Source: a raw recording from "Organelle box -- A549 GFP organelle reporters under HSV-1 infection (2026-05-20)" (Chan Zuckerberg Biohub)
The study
Live A549 human lung adenocarcinoma cells, each well carrying one GFP-tagged organelle marker, were left uninfected or infected with mCherry-tagged herpes simplex virus 1 (HSV-1) at MOI 3, and imaged every 3 h on a spinning-disk confocal.

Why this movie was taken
It is one of 9 uninfected control fields (well D2) for the MAP4 marker, to compare with 16 infected fields (well C2). It was not chosen for what it shows and may be uneventful. Four panels show one field: top left, GFP-tagged MAP4 (microtubules), maximum projection that may not span the cells' whole depth; top right, label-free phase, reconstructed from brightfield, one plane; bottom left, the virus's mCherry channel, one plane; bottom right, Hoechst (DNA), one plane. There are 8 frames, at 0 to 21 h after virus was added to the infected wells; 0.349 µm per pixel. Cells can move, divide or detach unseen between frames. Fluorescence is shown at fixed contrast with gamma 0.7, and the brightest parts can saturate. Bleaching, drift and focus are not corrected. Fields of one well may overlap and are not independent replicates.

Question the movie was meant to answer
Without virus, how do the microtubule marker, cell outlines, nuclei and signal in the mCherry channel look over 21 h, and does anything change?

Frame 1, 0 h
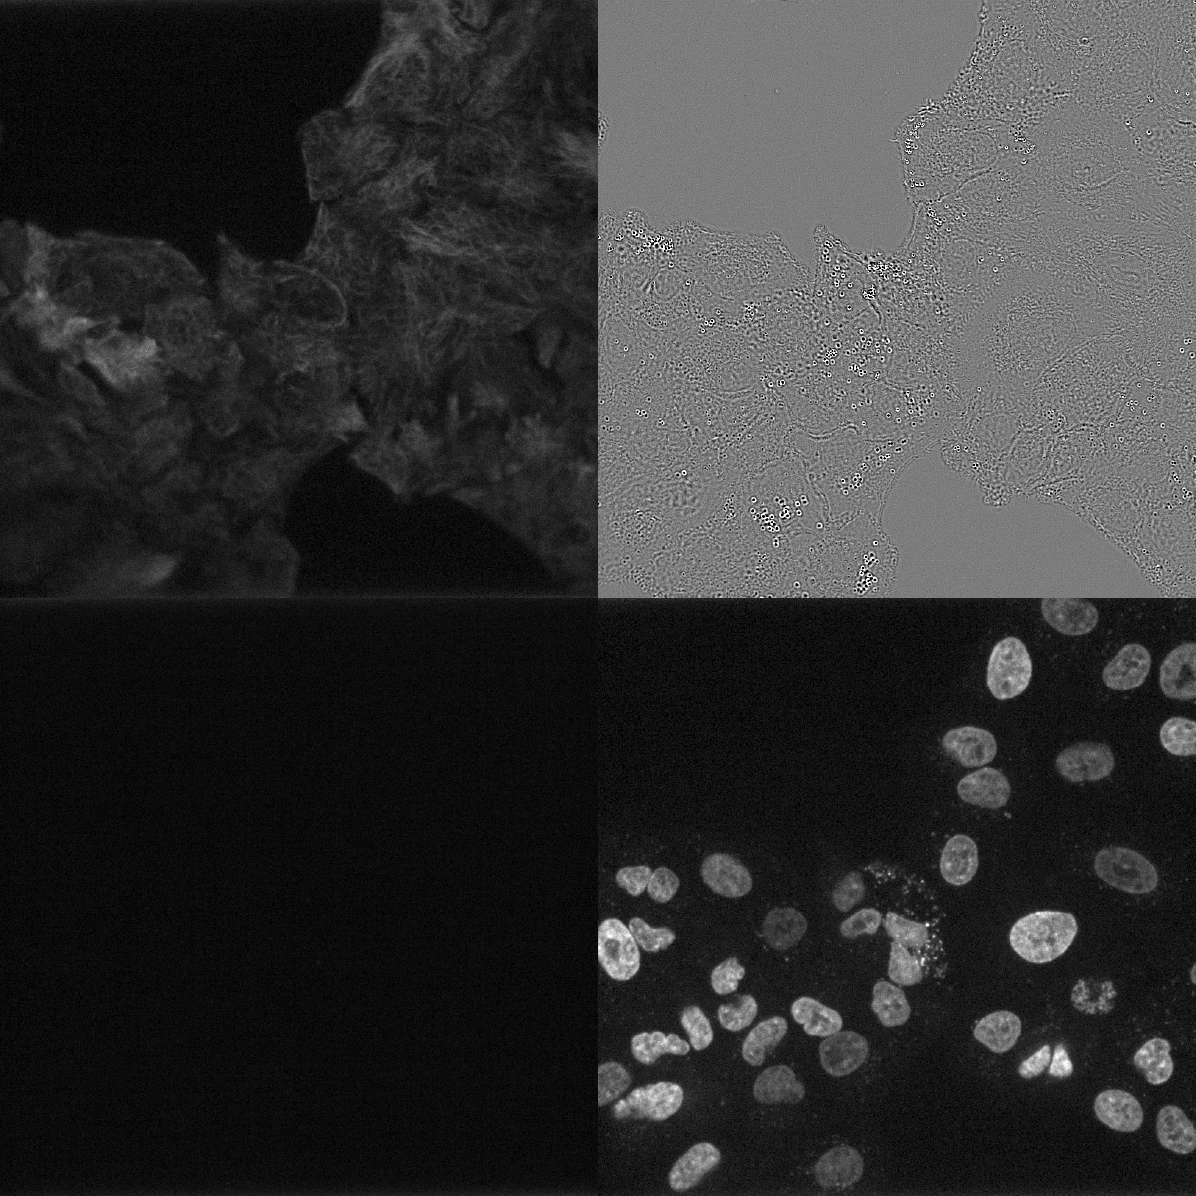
These A549 cells are carcinoma-derived lung epithelial cells that spread as a cohesive sheet, and here two islands have nearly merged, leaving cell-free gaps bordered by flat cell edges. MAP4 binds along microtubules and stabilises them, so its GFP tag reports the tracks on which dynein and kinesin move cargo. In other work, incoming HSV-1 capsids ride dynein along these tracks to the nucleus, and infection later rearranges the array. These cells received no virus, so they show what growth, division, crowding and 21 h of imaging do by themselves.

The sheet looks alive and proliferating. MAP4 lies in fine filaments that fan through the cytoplasm and curve around nuclei, as expected of interphase arrays, with levels that differ between cells. One nucleus has condensed its chromatin into clumps, so that cell is probably entering mitosis; a nearby pair of small, bright, compact nuclei is probably newly divided daughters. Nuclei are smoother and well spaced in the spread right-hand island, but closer together and often lobed in the crowded left one. Refractile droplets, perhaps lipid, fill some cells. Hoechst-positive specks arc beside one central nuclear cluster; they could be dye in lysosomes or DNA debris. The mCherry channel shows only background, as expected without virus.

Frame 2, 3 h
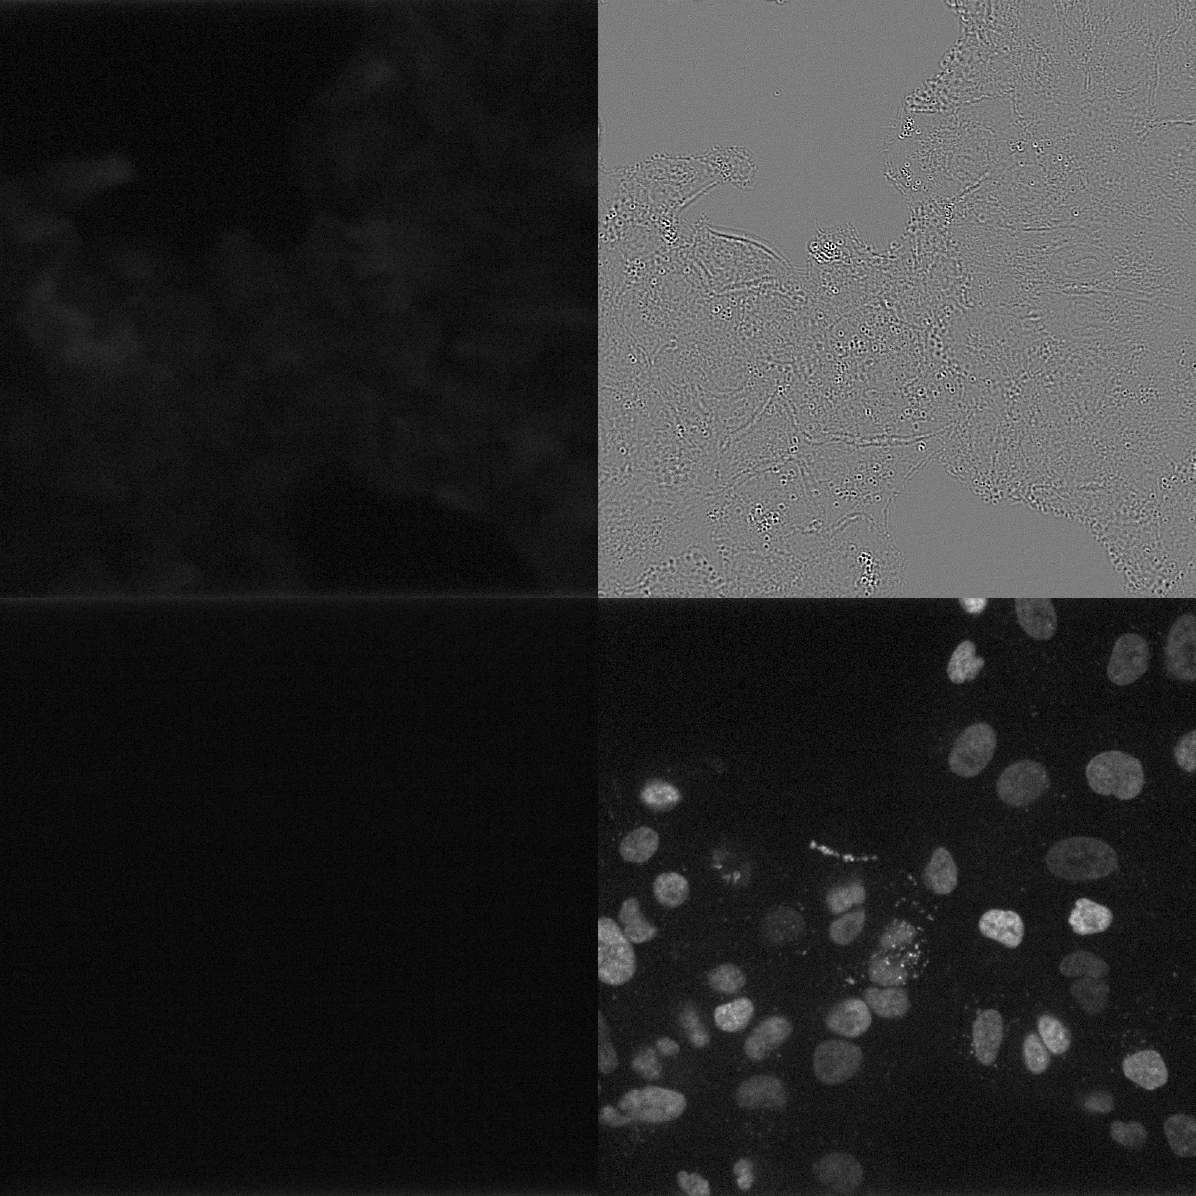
The sheet keeps dividing and spreads into open space. The compact daughter pair now has larger, rounder, less intense nuclei, as expected when chromatin decondenses in early G1. The clumped nucleus is gone and two faint, touching nuclei lie nearby, so that cell probably completed mitosis. The large bright nucleus beside it has been replaced by two smaller bright ones, probably daughters too, although division itself fell between frames. At the left island's edge another cell is probably in mitosis now: its smooth oval nucleus has given way to short, bright chromatin bars in haze, and its body has drawn back behind a thick, smooth border.

On the left island, a cell has pushed a broad protrusion roughly 20 µm into the upper gap, with a nucleus behind it; the right island also advances at its upper edge. MAP4 is much fainter and its filaments are unresolved, but the cells remain spread, and nuclear and phase detail softens too, so defocus is likelier than microtubule loss. Hoechst specks now overlie the central nuclei, and a beaded Hoechst-positive string about 23 µm long, possibly DNA debris, appears at the free edge; a shifted plane could explain both. mCherry remains at background.

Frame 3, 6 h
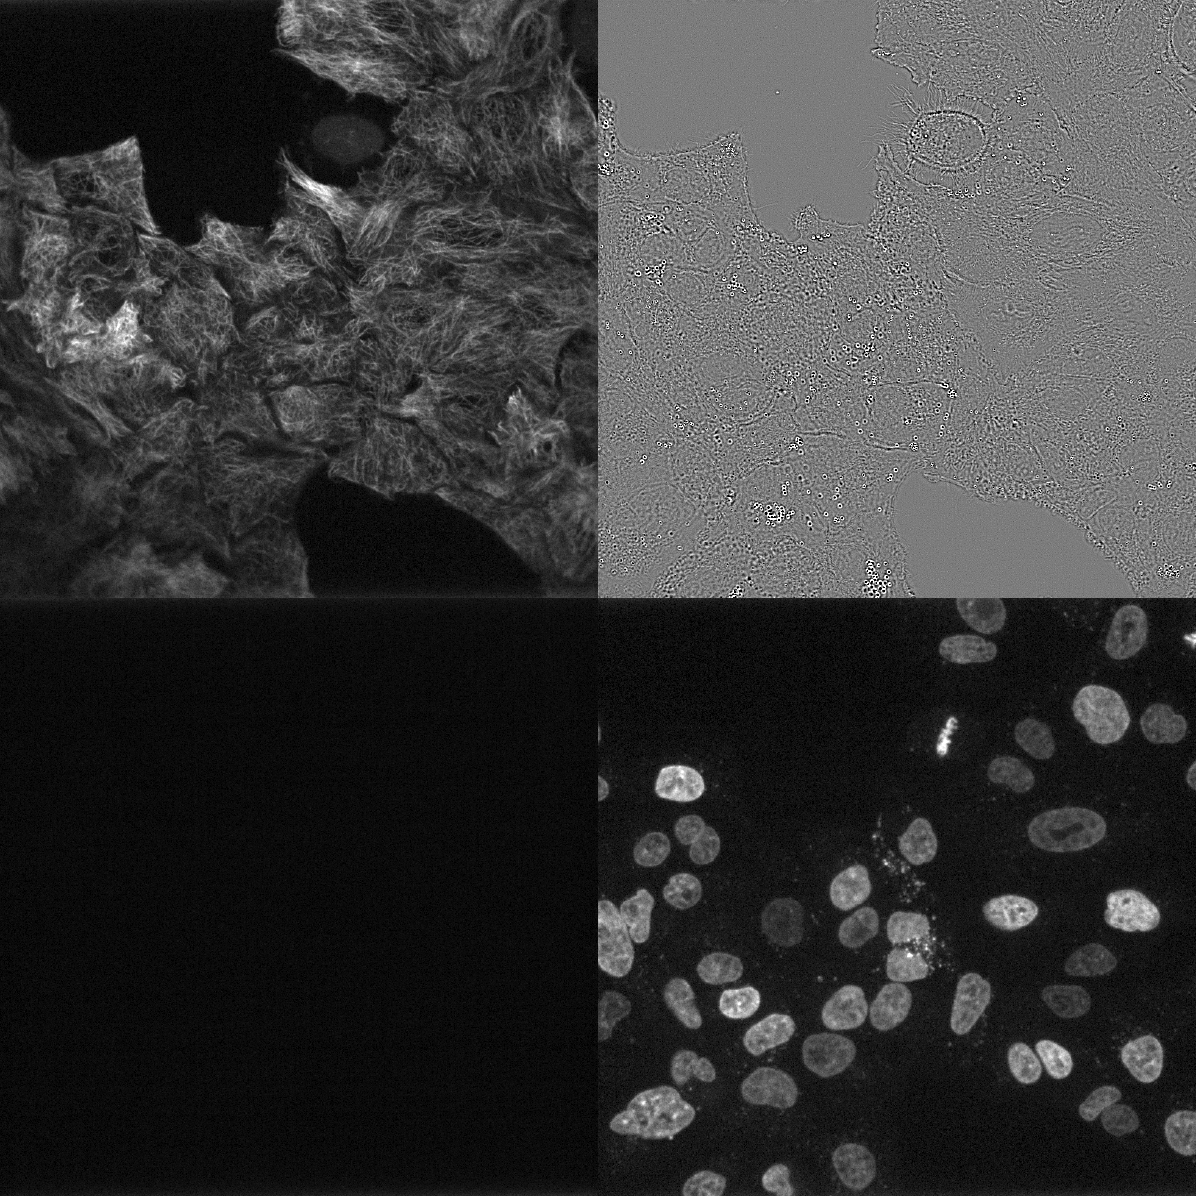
A cell at the upper gap is now in metaphase, so proliferation continues without virus, and this time the metaphase plate itself is resolved. Its chromosomes form a compact Hoechst-bright plate, and its rounded body has drawn back from the edge, leaving fine retraction fibres that probably keep it anchored. Its MAP4 is dim and mostly diffuse but brightest around the plate, probably where the spindle holds it. In other cells, mitotic kinases phosphorylate MAP4 and loosen its microtubule binding as the interphase array is rebuilt into a spindle; the projection may also miss part of the rounded cell. Another condensed figure at the right border is probably mitotic too, and two small, dim nuclei beside the metaphase cell may be new daughters. At the left island's edge, the cell with chromatin bars at 3 h has given way to two small, touching nuclei in flat, MAP4-filled cytoplasm, so it probably divided and respread within 3 h.

Neighbouring cells again show dense MAP4 filaments, supporting defocus as the cause of the 3 h dimming. The left island's protruding cell has spread into a broad, microtubule-filled front. The beaded Hoechst string is gone, with scattered specks nearby; cells may have gathered up debris, or the plane has moved off it. mCherry stays at background.

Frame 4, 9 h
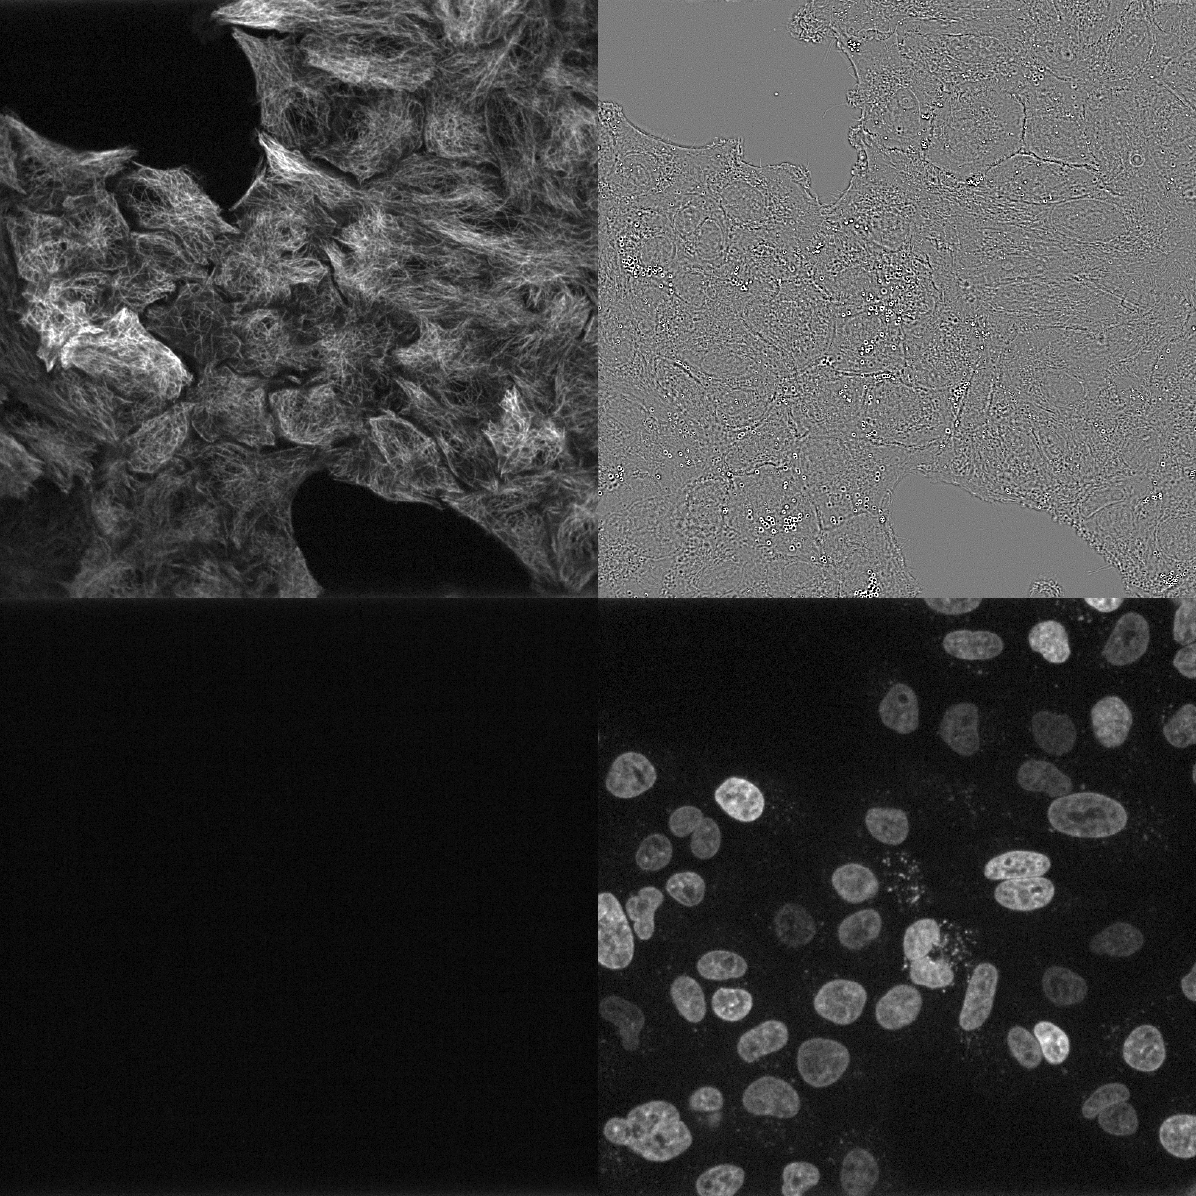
The metaphase cell has probably finished dividing and rejoined the sheet. Its plate is replaced by two dim, smooth nuclei about 23 µm apart, while the older neighbouring nuclei can still be traced, and the cells there are flat and filled with MAP4 filaments. This fits daughters that rebuilt their interphase arrays and respread within 3 h, though the split itself was not seen. A nucleus pair also stands near the right-border mitotic figure.

Both islands advance into the upper gap: the right edge now reaches past the spot where the mitotic cell stood, and a bright-nucleus cell on the left has moved about 22 µm. Two bright nuclei, probably the sisters that appeared at 3 h and about 42 µm apart at 6 h, now seem to lie pressed together; neither has lost the half of its Hoechst signal that a fresh division would take.

The central nuclei curve around the Hoechst specks, favouring perinuclear lysosomes over loose debris. MAP4 is brighter and sharper, arguing against bleaching as the main cause of the 3 h dimming. mCherry stays at background.

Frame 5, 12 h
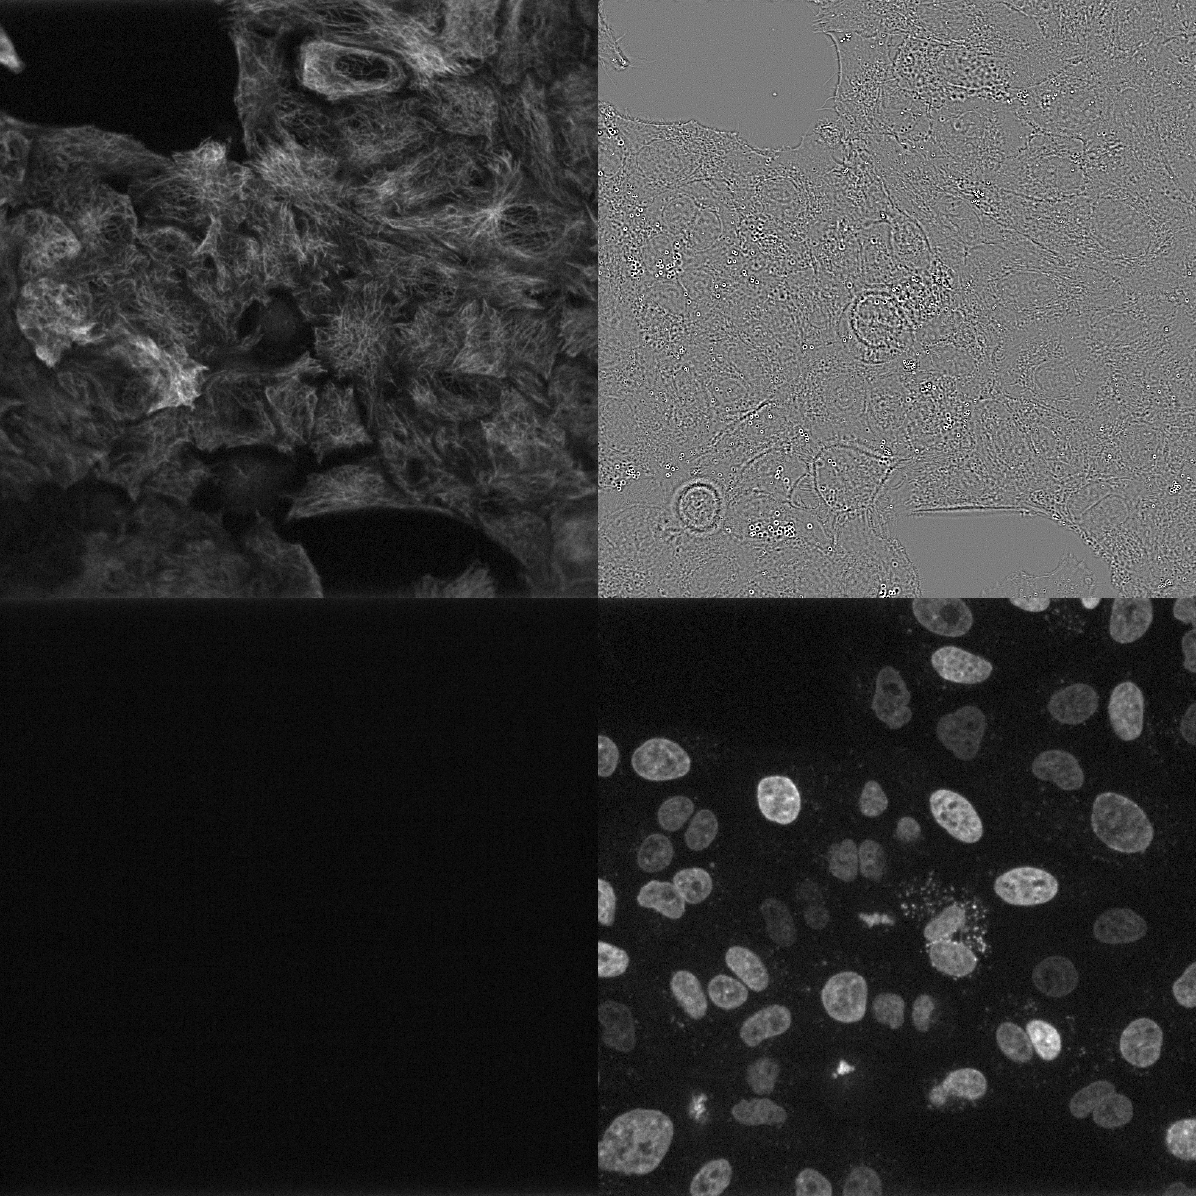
Divisions cluster in the crowded centre and left of the sheet, with three cells probably in mitosis at once. Below the upper gap, one has rounded up around a ragged Hoechst-bright plate; one beside the lower gap and one farther off in the left island hold compact, condensed chromatin. All three have dim MAP4 without interphase filaments where neighbours keep them, as at 6 h, so this change belongs to mitosis and needs no virus. In the cell beside the lower gap, the remaining MAP4 gathers tightly around the chromosomes, probably on the spindle. Between the first two, one nucleus has become two small, dim ones in two small MAP4-filled cells, a probable division completed within the interval. Other small pairs nearby may also be daughters.

The two bright nuclei pressed together at 9 h now lie about 35 µm apart, so they were probably in separate, mobile cells. In the right island, MAP4 filaments radiate from a point beside one large nucleus, probably its centrosome.

Cells have filled the notch of the upper gap and now span the top of the lower one with a taut edge. MAP4 is dimmer overall, with focus a possible cause. mCherry stays at background.

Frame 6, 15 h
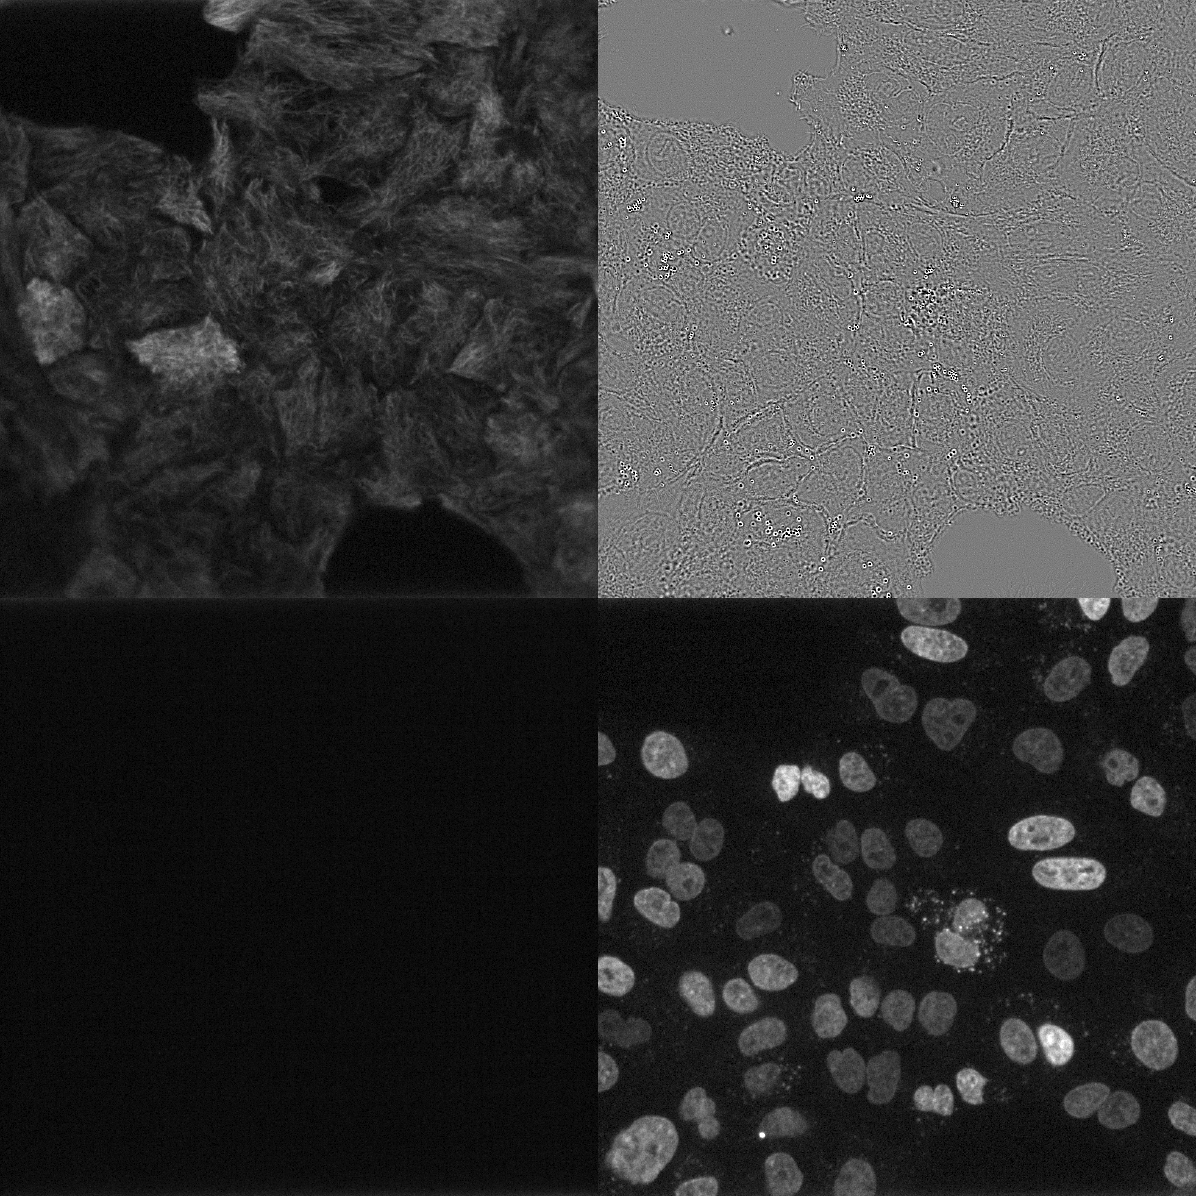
All three cells that were mitotic at 12 h have probably finished dividing. Each condensed figure is gone, and MAP4 filaments again cross the sites of the dim mitotic bodies, so the change was temporary. The central ragged plate gives way to two small, dim nuclei stacked across its axis, as expected when chromatids separate perpendicular to the plate. The figure beside the lower gap leaves a pair, but the one in the left island leaves a lobed cluster, perhaps touching daughters or uneven segregation.

Other cells probably divided unseen. Near the upper gap, a bright nucleus is now two compact, irregular ones, probably very early G1, and at the top of the lower gap a bright, lobed nucleus has likewise become two, one of them two-lobed. Single large nuclei in the centre and right island have become pairs; the latter stood beside the radiating MAP4 focus at 12 h, so that cell may then have been nearing mitosis.

The two mobile bright nuclei seem to have come together again, side by side, one moving about 30 µm. The Hoechst specks stay with the central nuclei, further favouring lysosomes. The right island advances into the upper gap, while a protrusion in the lower gap has disappeared. MAP4 is dimmer sheet-wide, so focus or bleaching is possible. mCherry stays at background.

